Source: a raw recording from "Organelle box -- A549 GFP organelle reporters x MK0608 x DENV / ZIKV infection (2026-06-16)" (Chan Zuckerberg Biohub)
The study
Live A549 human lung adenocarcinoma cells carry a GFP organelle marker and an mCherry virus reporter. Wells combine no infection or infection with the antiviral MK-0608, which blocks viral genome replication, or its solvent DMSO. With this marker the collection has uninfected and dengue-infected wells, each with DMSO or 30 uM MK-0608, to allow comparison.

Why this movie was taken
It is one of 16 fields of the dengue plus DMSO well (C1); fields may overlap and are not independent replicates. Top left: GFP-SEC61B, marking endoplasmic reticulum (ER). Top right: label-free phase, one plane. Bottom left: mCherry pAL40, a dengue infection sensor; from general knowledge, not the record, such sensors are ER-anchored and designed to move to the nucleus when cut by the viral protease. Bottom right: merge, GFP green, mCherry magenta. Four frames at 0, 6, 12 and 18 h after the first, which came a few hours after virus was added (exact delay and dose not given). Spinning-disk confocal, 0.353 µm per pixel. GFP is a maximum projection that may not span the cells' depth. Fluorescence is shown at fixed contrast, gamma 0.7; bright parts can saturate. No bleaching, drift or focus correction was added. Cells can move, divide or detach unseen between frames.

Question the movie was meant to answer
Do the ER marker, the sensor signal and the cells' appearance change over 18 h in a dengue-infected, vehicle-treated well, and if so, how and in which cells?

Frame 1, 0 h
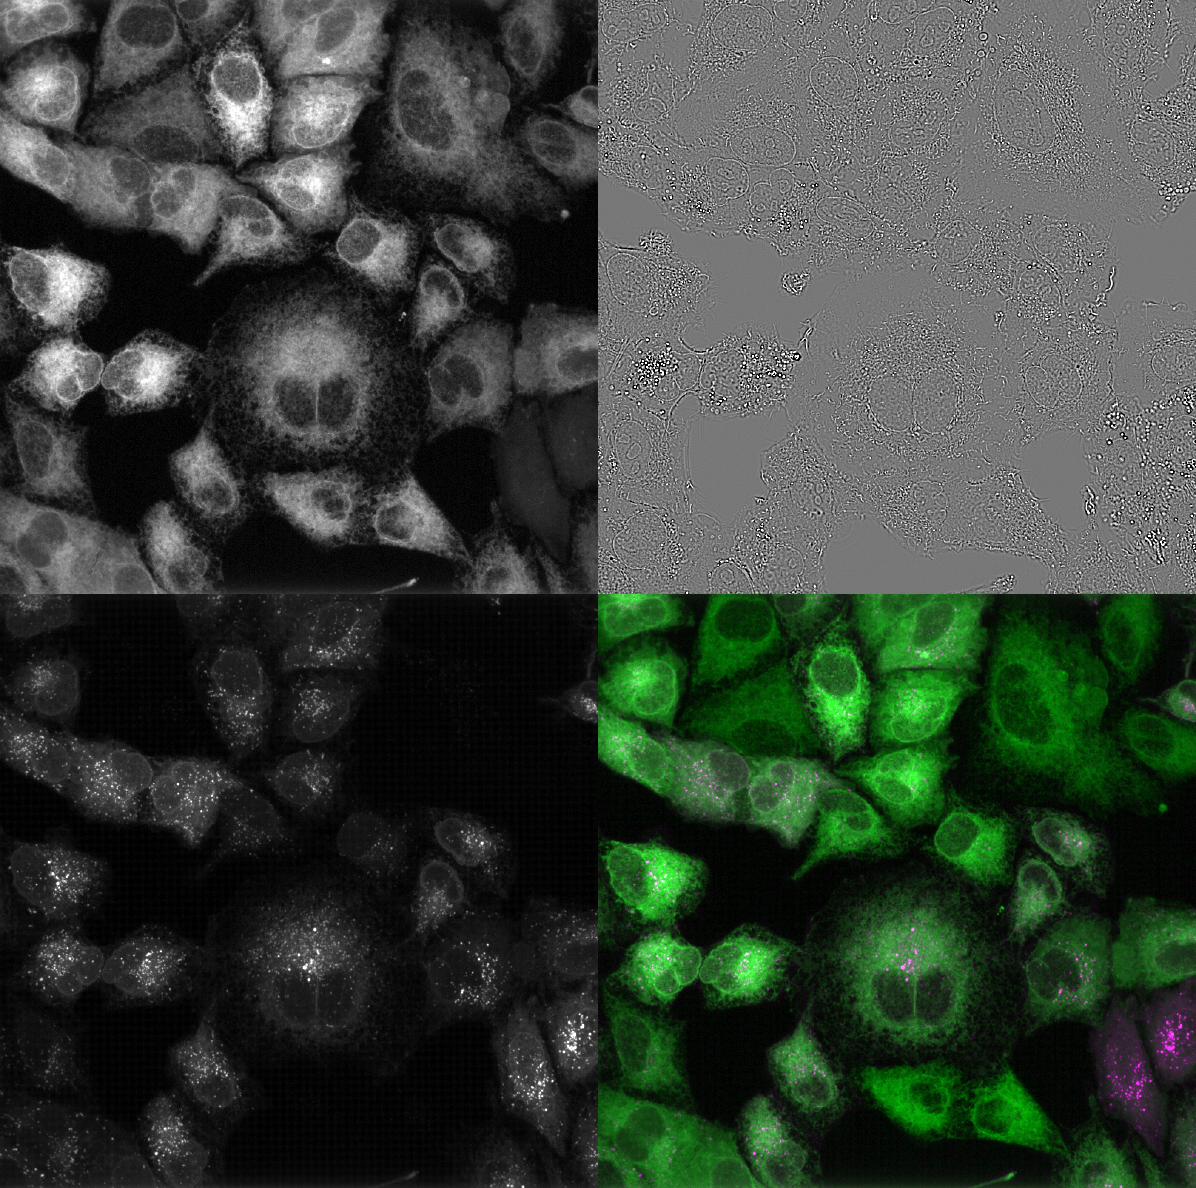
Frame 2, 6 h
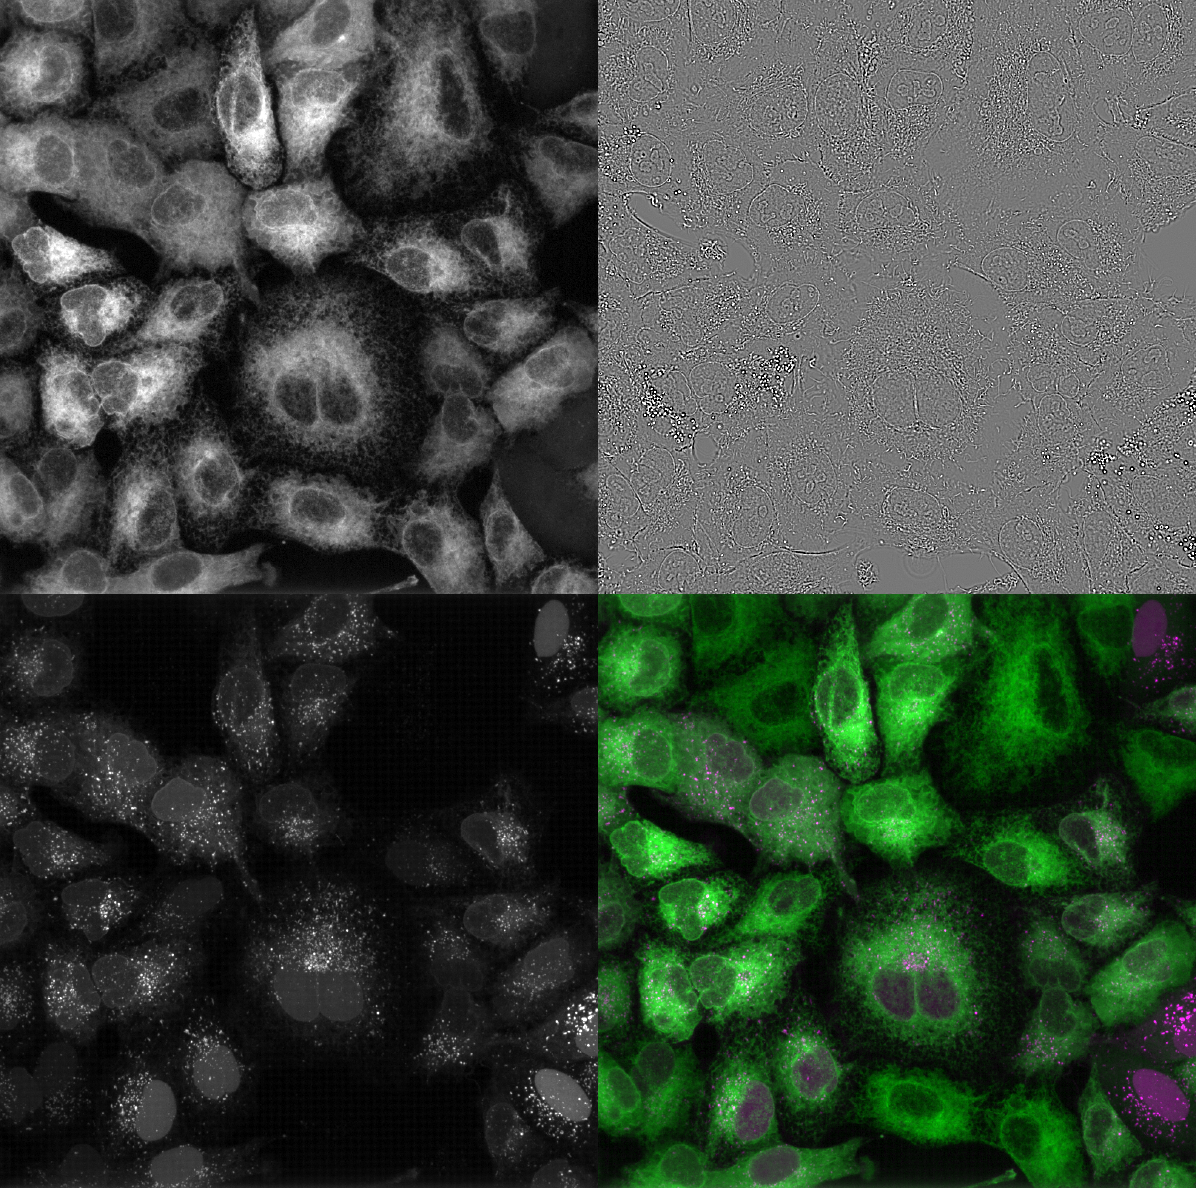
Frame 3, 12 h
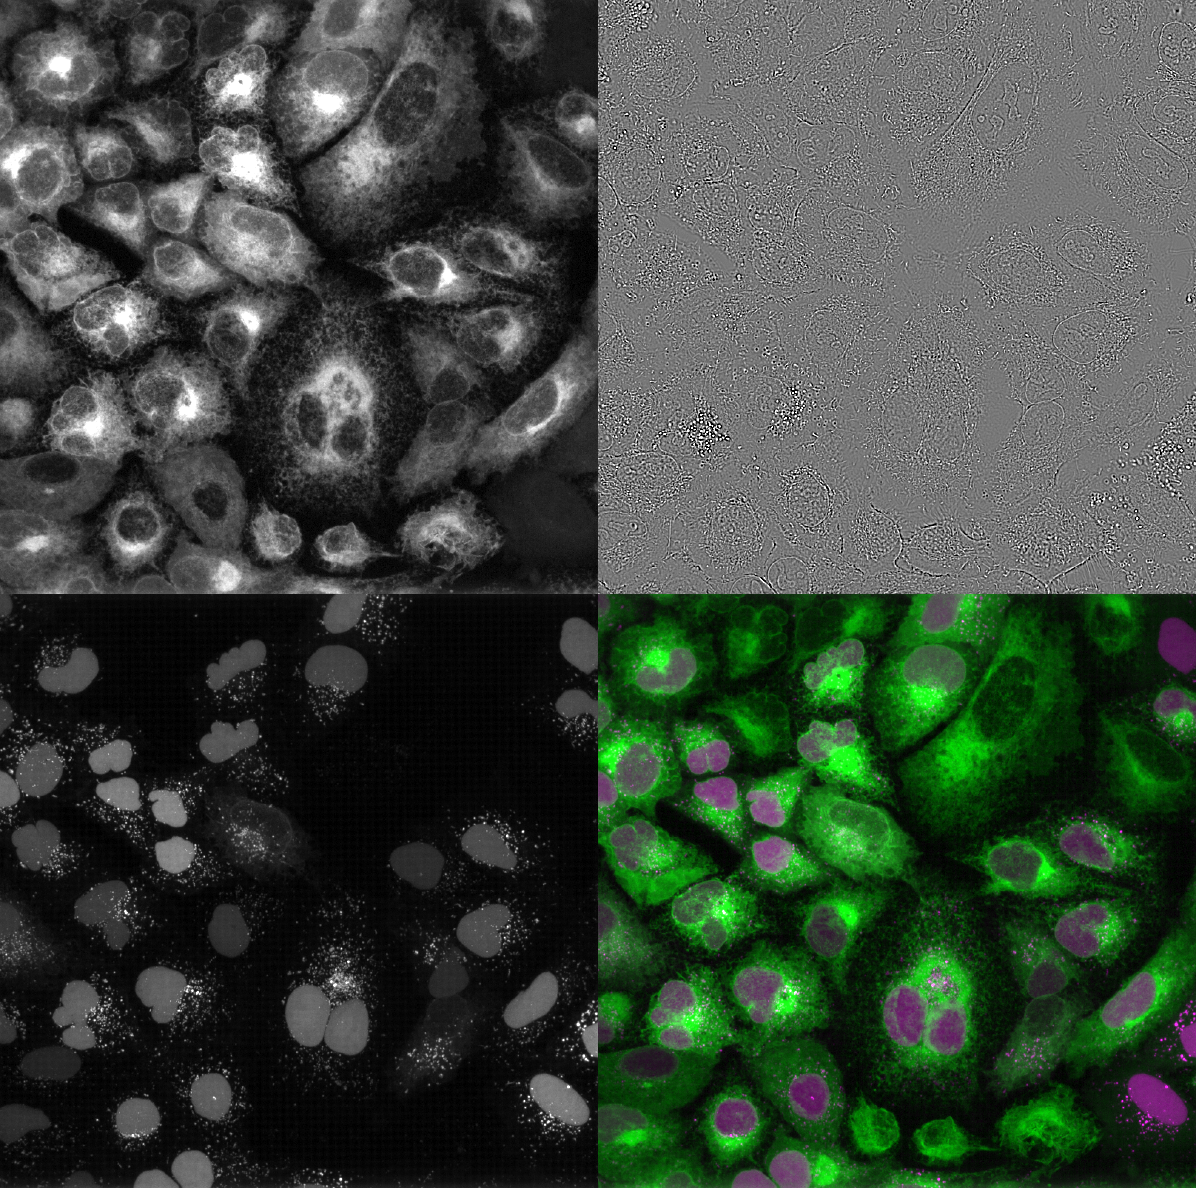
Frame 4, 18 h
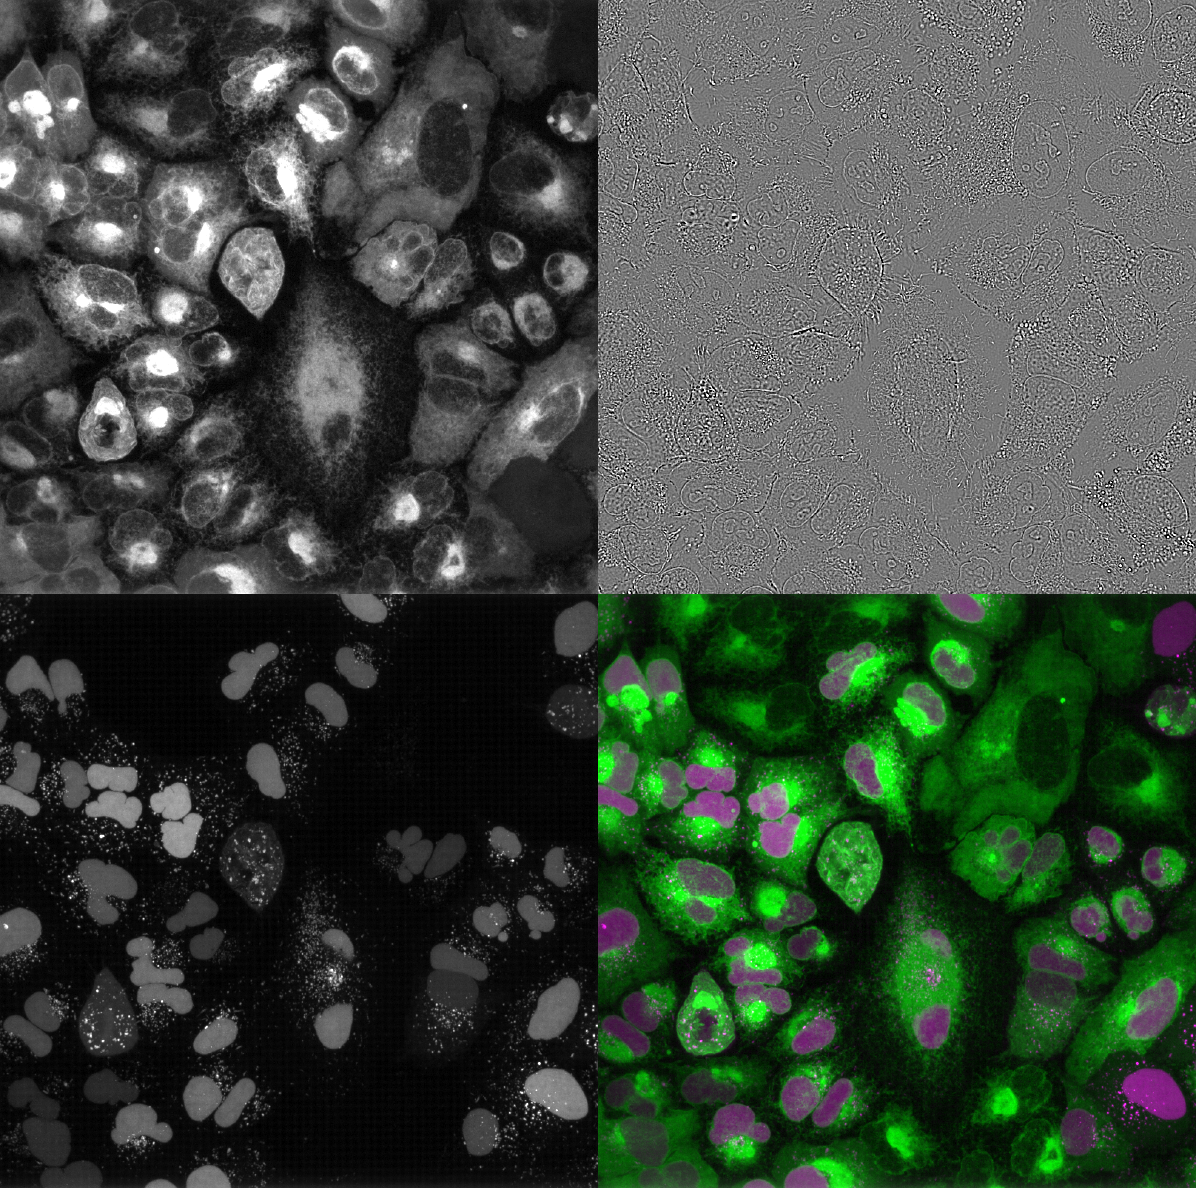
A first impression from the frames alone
Protease reporting and ER condensation may be two separable stages with different dependence on genome replication. In this field sensor-filled nuclei appear by 6 h, while dense SEC61B patches become common only at 12-18 h. The binucleate cell shows this order within one cell. According to the counts in the notes, MK-0608 wells reach similar numbers of filled nuclei by 18 h with almost no rise in patches. Protease made from incoming or residual genomes may therefore suffice to cut the sensor, while ER condensation needs replication or a higher dose of viral membrane protein. Simple delay is the main alternative: drug-treated cells may form patches later than 18 h. Only one well per condition was compared.

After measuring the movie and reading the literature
Antiviral-treated cells: sensor fills, fewer ER patches
In two fields of one dengue-infected well given the replication blocker MK-0608, the virus-protease sensor filled nuclei about six hours late, and 11 of 60 filled cells scored as having a dense ER patch at 18 h, against 50 of 75 filled vehicle-treated cells at 12 h; the cause is untested.

What cannot be tested comes first. There is one well per condition, no stain for viral RNA or protein, nothing after 18 h, and too few early-filled vehicle cells to compare the lag from sensor filling to patch. Cause and mechanism are therefore inferred.

In vehicle-treated dengue wells, A549 cells fill their nuclei with the mCherry sensor and gather the ER marker SEC61B into a dense patch beside the nucleus. The first reader proposed two separable stages, because MK-0608 wells fill nuclei but form few patches.

The dissociation is seen with a contrast measure. A detector that finds no filled nuclei in eight uninfected frames counts 29 and 46 in vehicle fields at 12 h, and 24 and 36 in drug fields at 18 h. Patches score in 50 of 75 filled vehicle cells and 11 of 60 filled drug cells. Matching 50 pairs for nuclear signal and nuclear/ring ratio leaves 30 of 50 against 9 of 50. All four field pairings agree, and my label-hidden scoring agrees in direction (11/18 vs 4/18).

Several measurements weaken it. Absolute patch brightness does not separate drug field D13 from vehicle field C11. Compact-spot counts rise in drug fields too. The vehicle fields already had more ER contrast at 0 h, although only they rose over time. GFP is a maximum projection, so rounding or crowding could brighten it; saturation works the other way.

The claimed order is shown in one cell. The binucleate cell has faintly filled nuclei at 6 h and condensed ER at 12 h, dispersed again by 18 h. In most cells both changes fall within one six-hour interval.

A pure six-hour delay does not explain the matched result, but a longer lag in drug-treated cells is open: three of ten drug cells filled at 12 h scored as having a patch at 18 h. Nor do the data show that protease from incoming genomes suffices. Sensor signal in drug wells climbs mainly between 12 and 18 h, as a delayed, leaky infection would, and 30 uM is only a few times the published EC50 of 5-15 uM. I prefer one programme with two thresholds: a saturable sensor fires at low viral protein, and condensation needs more.

The nearest paper, PMC9640912, showed sensor and perinuclear ER signal rising together. PMC10754076 showed ER compartments in step with viral RNA and made by NS1-4B alone. PMC11271582 separated remodelling from polyprotein cleavage. What is left as new is the cell-matched split under a polymerase inhibitor, in these four infected fields. dsRNA and NS3 staining with imaging to 36 h would decide.

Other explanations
1. Pre-existing well difference or drug effect on the ER marker (about 18%). For: one well each; C fields were more contrasted at 0 h; GFP around filled nuclei is higher in D (0.162 vs 0.115), which lowers PI; absolute brightness fails to separate D13 from C11. Against: the field measure rises over time only in C; adjusting for GFP leaves OR 0.13; PI of the few filled C cells at 6 h (2.20, n=7) equals that of filled D cells at 12 h (2.13, n=15), so the difference appears later.
2. Simple delay, including a longer lag to patches in drug cells (about 12%). For: 3/10 early-filled drug cells have PI>3 at 18 h; movie ends there. Against a pure 6 h shift: the matched C 12 h vs D 18 h difference; D has no fewer strongly filled nuclei one frame earlier (15 vs 7). A longer lag is untested.
3. Protease from incoming genomes suffices and condensation strictly needs replication, the reader's version (about 10%). For: filling with few patches. Against: late sensor rise; some drug cells with patches; ER clustering by NS1-4B expressed without replication (PMC10754076).
4. Segmentation, projection or saturation artefact (about 5%). Saturation lowers PI and works against the effect; but rounding or crowding can brighten a maximum projection.

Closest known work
Nearest: PMC9640912 (opened in part): FlavER, an ER-anchored NLS sensor with an ER marker in live DENV-infected U2OS cells. Same: nuclear translocation from about 8 h, half-maximum about 14 h, perinuclear ER signal rising with it. Differs: a positive correlation, no dissociation, and no polymerase inhibitor in the passages read.
PMC10754076 (opened in part): flavivirus concentrates ER in perinuclear compartments in step with vRNA from 16 hpi, also for DENV; NS1-4B alone clusters ER. Probably the same structure (inference). Differs: no protease sensor or polymerase inhibitor in the passages read.
PMC11271582 (opened in part): JNJ-A07 blocks vesicle packets with virtually no effect on polyprotein cleavage; vesicle packets can form by NS expression independent of RNA replication. Same: processing and remodelling can be pulled apart. Differs: NS4B inhibitor, plasmid system, electron microscopy.
PMC4862633 (opened in part): same compound (7DMA) on Zika; flavivirus EC50 5-15 uM. No ER imaging in the passages read.
PMC3896337 (abstract only): West Nile NS4B remodels the ER.
Left as new: only the cell-matched split between sensor filling and ER condensation under a polymerase inhibitor, in one well pair.

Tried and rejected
- The first nucleus detector (local threshold) found false filled nuclei in uninfected wells; replaced by a plateau detector with none.
- GFP-hole nuclei partly landed on gaps between cells, so uninfected tiles in the label-hidden test are a weak control.
- Linking cells over 6 h gave too few early-filled vehicle cells to compare lags.
- Absolute GFP brightness and compact-spot counts did not cleanly separate the conditions.
- A pure 6 h shift was tested by matching C at 12 h to D at 18 h and was not sufficient.
- A last search for related protease reporters was refused at the limit.

